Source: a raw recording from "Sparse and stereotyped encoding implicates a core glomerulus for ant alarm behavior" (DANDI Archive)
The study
The authors image odour-evoked calcium responses in the antennal lobe, the brain's first smell centre, of living clonal raider ants (Ooceraea biroi), and ask how alarm pheromones are represented across glomeruli and how alike this is between individuals.

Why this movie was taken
It is one of many recordings, each with one odour (alarm pheromone, general odorant or paraffin oil control), made to compare odours and ants; it was not chosen for what it shows. The ant is a 92-99-day-old adult worker expressing GCaMP6s in olfactory sensory neurons (ObirOrco-QF2, 15xQUAS-GCaMP6s; also ie1-DsRed); their axons brighten as calcium rises. The alarm pheromone 6-methyl-5-hepten-2-one (48%) is given from 2.3 to 7.3 s. Right antennal lobe; up is lateral, right is anterior, but the picture may be rotated or mirrored. Left: fluorescence, with dim planes brightened. Right: rise over the first two volumes, black (0% or less) to white (+220%); falls are not shown. Two-photon, 40 volumes about 1.2 s apart, 0-47.18 s; 0.385 µm per pixel. Each frame is a maximum projection of 8 of 33 planes (35-140 µm deep), so depth is lost and structures between planes can be missed. Sideways shifts were cancelled; remaining movement, depth drift or bleaching may mimic or hide changes.

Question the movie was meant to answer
Does fluorescence in the antennal lobe change around this odour, and if so where, when and for how long?

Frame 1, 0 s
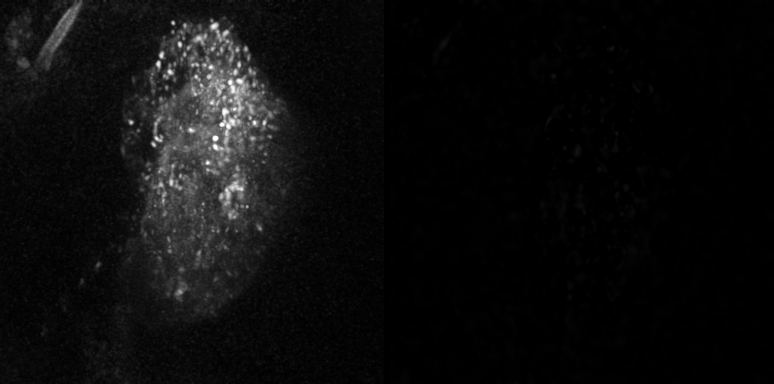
The antennal lobe is at rest, about two seconds before the alarm pheromone arrives. Olfactory sensory neurons in the antenna send their axons here and end in glomeruli, small knots of neuropil where they synapse onto projection neurons and local interneurons. In insects generally, neurons expressing the same odorant receptor converge on the same glomerulus, so an odour's identity becomes a spatial pattern of active glomeruli; ants have several hundred of them. When an odorant opens Orco-containing receptor channels, spikes reach the terminals, calcium enters and GCaMP6s brightens. Since the sensor sits only in sensory neurons, the movie reports the lobe's input, not its output.

The resting lobe appears as an elongated domain of faint, diffuse axonal neuropil, with bright puncta crowded toward one end, probably the lateral one. These puncta may be axon bundles cut across, varicosities or sensor-rich deposits; resting brightness mixes expression level with calcium, so they need not be active. The rise map is almost empty, as it must be for a volume belonging to its own baseline, and its faint specks are probably noise or slight movement. The test is whether 6-methyl-5-hepten-2-one recruits a few discrete glomeruli or much of the lobe, and how long their calcium stays raised.

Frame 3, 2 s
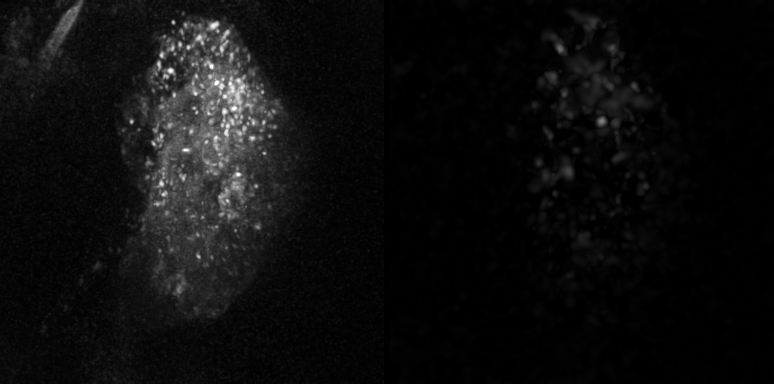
The antennal lobe has just met the odour edge, but most of what changes looks like the brain moving rather than sensory neurons firing. This volume starts at about 2.4 s, barely after delivery begins. Resting puncta that held their arrangement through the preceding volume are now rearranged: some vanish, others appear, and a rounded outline on the lobe's flank becomes clearer. A fibre-like structure outside the lobe dims too, which an odour response would not explain. The ant probably shifted the tissue in depth, by muscle contraction or perhaps a startle to the stimulus, bringing different axon profiles into the imaged planes.

The compact specks of rise scattered across the lobe fit this reading. The weak, broader patches toward the probable lateral end are harder to dismiss: they could be early calcium entry into terminals there, since GCaMP6s rises over hundreds of milliseconds. No strongly active glomerulus stands out yet; a true response should strengthen and hold its position while odour continues.

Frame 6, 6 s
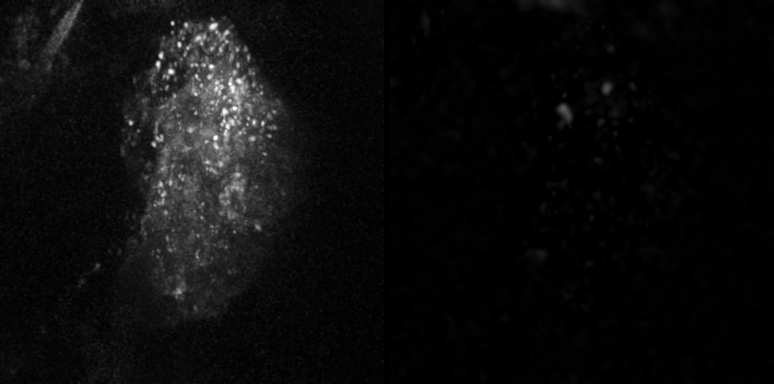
The lobe settles back towards its resting position while 6-methyl-5-hepten-2-one is still flowing, and this separates moved tissue from possible sensory input. Through about 5 s the axon profiles keep their displaced arrangement, and the broad lateral patches noted at 2 s persist with them, weaker in places but undiminished near the lateral tip. By 6 s the puncta rearrange, and within that one volume those patches collapse and most specks of rise vanish, including the brightest. Such a joint loss suggests they all came from displacement, so early calcium entry across the lateral end looks unlikely.

The best candidate for a response is a compact patch in the lateral half, probably towards the posterior flank. It strengthened at about 5 s, over two seconds after odour onset, and kept its place when the tissue returned. Axon terminals of one glomerulus, or part of one, may be filling with calcium there. A smaller round spot nearby also persists, but it was already present during the shift. Residual depth drift could still explain both, but any recruitment so far is sparse.

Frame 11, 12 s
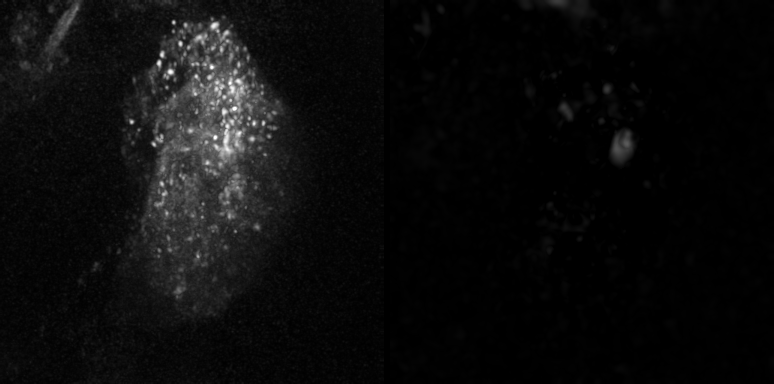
Sensory axon terminals in what looks like a single glomerulus are now filling with calcium, mostly after odour delivery stopped at 7.3 s. A faint trace appears at about 8 s in the lateral half, towards the anterior flank. It strengthens with each volume to a rise of about 50% by 12 s, a smooth oval roughly 7 by 11 µm, while the raw neuropil there gains a diffuse glow among axon profiles that mostly hold their places. Growth in one place with glomerulus-like shape is hard to get from displacement, although faint change in the fibre outside the lobe shows some drift persists.

The lag is puzzling. Odour may linger or arrive late at the antenna, and GCaMP6s lags calcium, but seconds of continued rise suggest ongoing input. Late peaks are expected in this preparation: in related work on these ants, the first five volumes were treated as baseline because responses were not yet typical, and the peak was scored in volumes 9 to 14 (PMC11265976). An off-response or spontaneous activity remains possible. Most of the lobe stays quiet. The posterior patch favoured at 6 s lost about a third of its rise by 7 s and then held as a weak remnant, so it is now the weaker candidate, either a small response or residual displacement.

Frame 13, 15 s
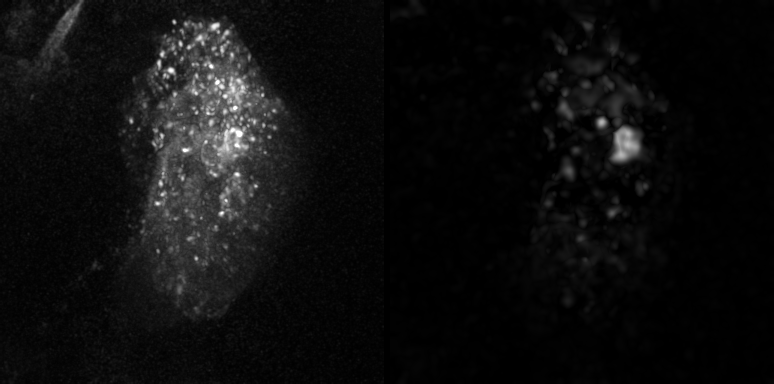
The sensory terminals in the anterior-flank glomerulus keep gaining calcium, now more than seven seconds after odour delivery ended, but tissue movement is again adding to the signal. The rise there strengthens in both new volumes, and the matching neuropil brightens among its axon profiles. By 15 s its smooth oval has become lobed and grainy and covers over half as much area again as at 13 s, so part of the last jump probably comes from puncta shifting into the imaged planes. A small round spot beside it also grows stepwise. It stood in the same place, about as bright, during the first tissue shift and vanished when that shift reversed, so it is probably a displaced punctum rather than a second terminal field.

The weak rises that spread through the lobe, mostly between 13 and 15 s, are less convincing as recruitment. They appear as axon profiles rearrange and the fibre outside the lobe changes form, which suggests depth drift. The broad lateral patches resemble those at 2 s, which collapsed as the tissue returned; delayed calcium entry there is possible, but would have to outlast this shift.

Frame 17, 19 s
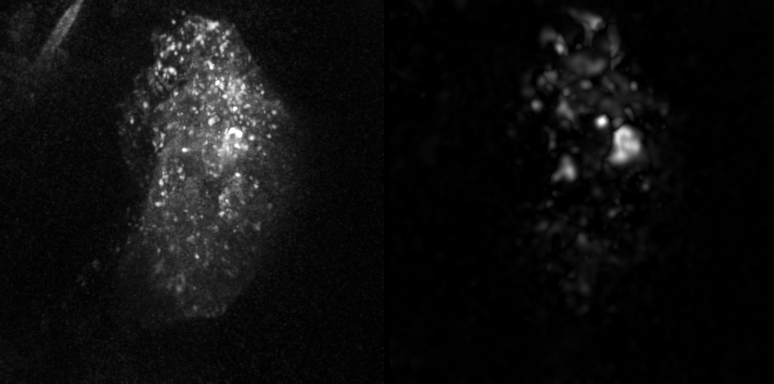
The anterior-flank glomerulus still holds its calcium high about 12 s after odour delivery ended, and its rise has slowed but not stopped. It dips slightly at 16 s, then climbs again, from about 115% to 145% by 19 s, with the same lobed shape, as its bright core becomes clearer in the raw neuropil. Since the surrounding axon profiles barely move after 16 s, this late gain probably reflects calcium more than displacement. Lingering odour, sustained firing or slow calcium clearance could all maintain it.

The small round spot beside it, a patch towards the posterior flank and puncta at the lateral tip behave differently: they build up between 13 and 16 s as the tissue shifts, and afterwards gain proportionally less. All three also stood out during the first shift around 2 to 5 s and largely disappeared when it reversed, so displaced tissue resting in a new position explains them better than new recruitment. The broad lateral patches follow the same pattern. They persist because the shift does, and are probably displaced tissue as well.

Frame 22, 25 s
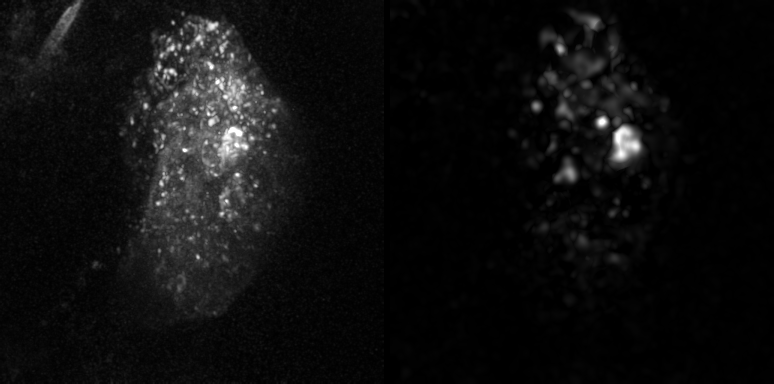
The sensory terminals in the anterior-flank glomerulus show no recovery about 18 s after odour delivery ended; their calcium is still creeping up, the rise growing from about 145% at 19 s to 165% by 25 s. Over the same seconds the neighbouring round spot, the lateral-tip puncta and the broad lateral patches stay nearly level and the axon profiles hold still, so this slow climb belongs to the glomerulus rather than to a lobe-wide change. GCaMP6s usually decays within a few seconds once calcium falls, which makes slow sensor decay alone an unlikely cause. Continued firing, perhaps driven by concentrated odour lingering on the antenna or in the air, or poor calcium clearance could maintain it. Spontaneous activity unrelated to the odour also remains possible.

Displacement may still supply a static part of the signal, because the axon profiles keep the arrangement they took by 16 s and have not returned to their resting places. The patch towards the posterior flank drops at 24 s but regains most of it by 25 s, a brief flicker rather than a decay. Faint medial rises come and go between volumes, so they show no lasting recruitment of other glomeruli.

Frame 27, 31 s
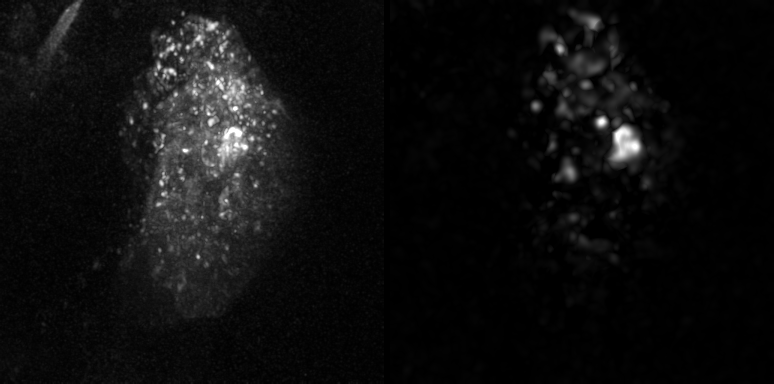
The anterior-flank glomerulus flattens out, with no sign of recovery almost 24 s after odour delivery ended. Its rise edges up by only a few per cent of its value to about 30 s and slips back by 31 s; its lobed outline holds, and the middle fills slightly between its bright cores. That change is too small to separate from slight drift, and any gain in the brightest parts may be lost near the top of the map's range. If the signal is calcium, entry and removal in these terminals are nearly balanced, which suggests continuing input or impaired clearance rather than the tail of a brief odour pulse.

The surrounding axon profiles also keep their displaced arrangement, so a static contribution from moved tissue remains. The round spot and broad lateral patches stay nearly level, while the posterior patch flickers from volume to volume without a trend that matches the glomerulus. No further glomerulus is lastingly recruited; faint medial specks only flicker.

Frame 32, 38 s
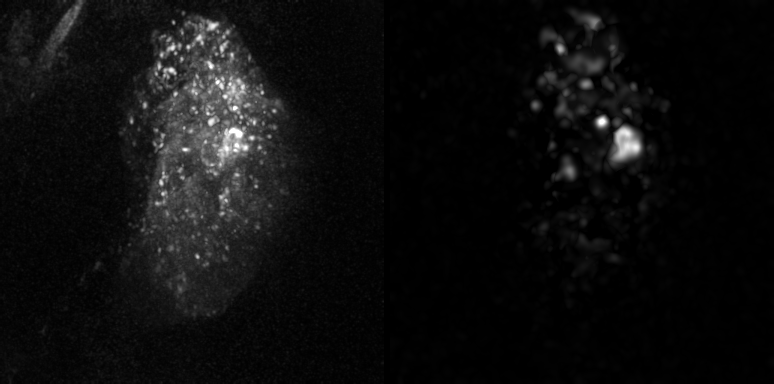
The sensory terminals in the anterior-flank glomerulus reach their strongest signal of the movie at about 33 s, stay high to 36 s, then show a first clear loss, about 30 s after delivery ended. By 38 s the medial part and bright core have dimmed while the lobed outline stays, and the raw neuropil glow weakens slightly there too. This could be the start of recovery as firing fades or calcium is cleared, but a single volume cannot separate that from a fluctuation.

The posterior patch argues for caution: it jumps between 33 and 34 s, holds to 36 s and then halves in the same volume as the glomerulus, with the lateral-tip puncta and weaker rises elsewhere also dimming. Tissue outside the lobe near the fibre also changes slightly, so a small depth drift may contribute to both the gain and the loss. The neighbouring round spot loses only a little and most axon profiles keep their displaced arrangement, so the tissue has not returned to rest.

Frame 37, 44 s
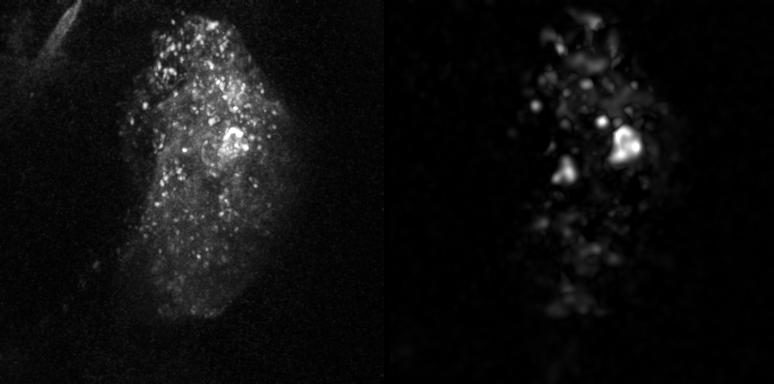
The anterior-flank glomerulus still has not recovered almost 37 s after odour delivery ended, and the loss at 38 s now looks more like tissue movement than calcium clearance. At 39 s the lobe slips part of the way back towards its resting arrangement, then out again by 44 s. The glomerulus dims further at 39 s and regains its bright cores by 44 s. The round spot, the posterior patch, the lateral-tip puncta and the broad lateral patches dip and return with it, so displacement probably moved them all; a shared change in firing is less likely.

The dip is informative: at 39 s the posterior patch nearly disappears and the round spot loses over half of its rise, yet the glomerulus remains raised by about 135%. Much of its signal therefore probably is lasting calcium, with displacement adding to it.

The posterior patch's jump between 42 and 44 s comes with weak rises across the medial lobe and a sharper medial border, which favours renewed displacement over late recruitment of glomeruli.

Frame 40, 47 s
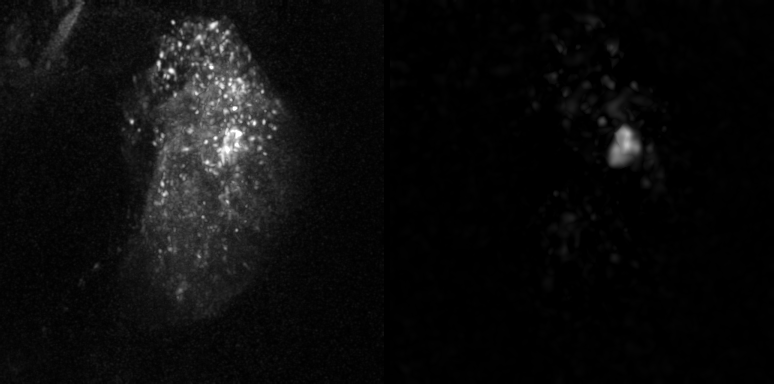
The lobe shifts back towards its resting position in this last volume, and the anterior-flank glomerulus is still strongly raised about 40 s after odour delivery ended. Between 46 and 47 s the axon profiles rearrange and the fibre outside the lobe blurs. The broad lateral patches nearly vanish, the round spot shrinks to a faint remnant, and the posterior patch, already weakening, disappears. Such a joint collapse within one volume is too fast and widespread for calcium clearance, so most of that signal was displaced tissue, which largely settles the broad lateral patches.

The glomerulus instead loses its sharp bright cores and about a quarter of its rise, returning to a smoother oval that is larger and about twice as raised as at 12 s. Displacement probably supplied the cores, while lasting calcium in the sensory terminals supplies the rest. The movie therefore supports one sparse, delayed and unrecovered rise. Its lag alone leaves the cause open, but in another recording of this ant with the same odour a glomerulus in the matching place also rises from about 10 s and stays raised to the end, which makes 6-methyl-5-hepten-2-one the likely cause and a chance burst of spontaneous firing unlikely.

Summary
Olfactory sensory neurons carry odour information from the antenna to glomeruli in the antennal lobe; when they fire, calcium enters their terminals and GCaMP6s brightens. The lobe was quiet at 0 s. Around odour onset, at about 2.4 s, the tissue shifted, and it settled back by 6 s, taking most of the early specks of rise with it. From about 8 s, just after delivery ended, the terminals in what looks like one glomerulus near the anterior flank began to fill with calcium, forming a smooth oval by 12 s. A second displacement between 13 and 16 s added bright cores there, and brought back a round spot and broad lateral rises already seen in the first shift. These then held nearly level while the glomerulus kept climbing slowly, to a maximum near 33 s. All dipped together at 38-39 s as the tissue partly returned, and at 47 s most vanished when it returned again. The glomerulus stayed raised by about 115%, twice its 12 s level, so its sensory input, or the calcium it left behind, outlasted the odour pulse by about 40 s.

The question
Yes, in one place. Fluorescence rises lastingly in one compact, glomerulus-sized region in the lateral half, near the anterior flank. The rise starts at about 8 s, is clear at 12 s, continues more slowly after 15 s to a maximum near 33 s, and has not recovered at 47 s. The frames at 12, 39 and 47 s are the best evidence, because axon profiles then lie nearest their resting positions while the glomerulus is bright. Those at 19 and 33 s overstate its strength and spread, because tissue is displaced. No convincing response appears during delivery, although brief or weak ones could be hidden by movement. This recording alone does not prove the odour's causal role, but another recording of the same ant with the same odour shows a matching glomerulus rising with the same lag and staying raised. Two other ants given this odour also show compact rises from about 8 to 10 s that last to the end. An isopropanol recording of this ant shows no comparable lasting rise there. No paraffin oil trial was available for comparison.

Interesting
The glomerulus responds late and does not recover. In the same ant, isopropanol raises a different compact region by about 5 s, during delivery, and that fades by about 30 s. Slow airflow or a general failure of calcium clearance therefore cannot easily explain the lag and persistence. Better candidates are 6-methyl-5-hepten-2-one clinging to the tubing or antenna, or prolonged firing of these particular neurons; in Drosophila, calcium signals in sensory neuron axons can start at, or outlast, odour offset (PMC5960692). I am fairly sure that the rise is real and odour-linked, but unsure what sustains it. A photoionisation detector at the antenna, longer recordings and lower concentrations would separate these.

The active region may be compartmental: a faint seam divides it at 12, 39 and 47 s, although its lateral and medial halves differ in strength by only about 10% or less. It could be two adjacent glomeruli, or one with unevenly active terminals. My confidence is low, because projecting several planes together can produce such a seam. Single-plane imaging with a neuropil or synaptic counterstain would test it.

The tissue first shifts around odour onset, which might suggest a startle or alarm movement. The comparison recordings weaken this: the other 6-methyl-5-hepten-2-one recording of this ant shows no clear shift then, whereas its isopropanol recording shows one at about 4 s. Slow drift or a response to airflow is equally possible. Filming body and muscle movement during alarm pheromone, general odorant and paraffin oil trials would show whether any of it is odour-specific.

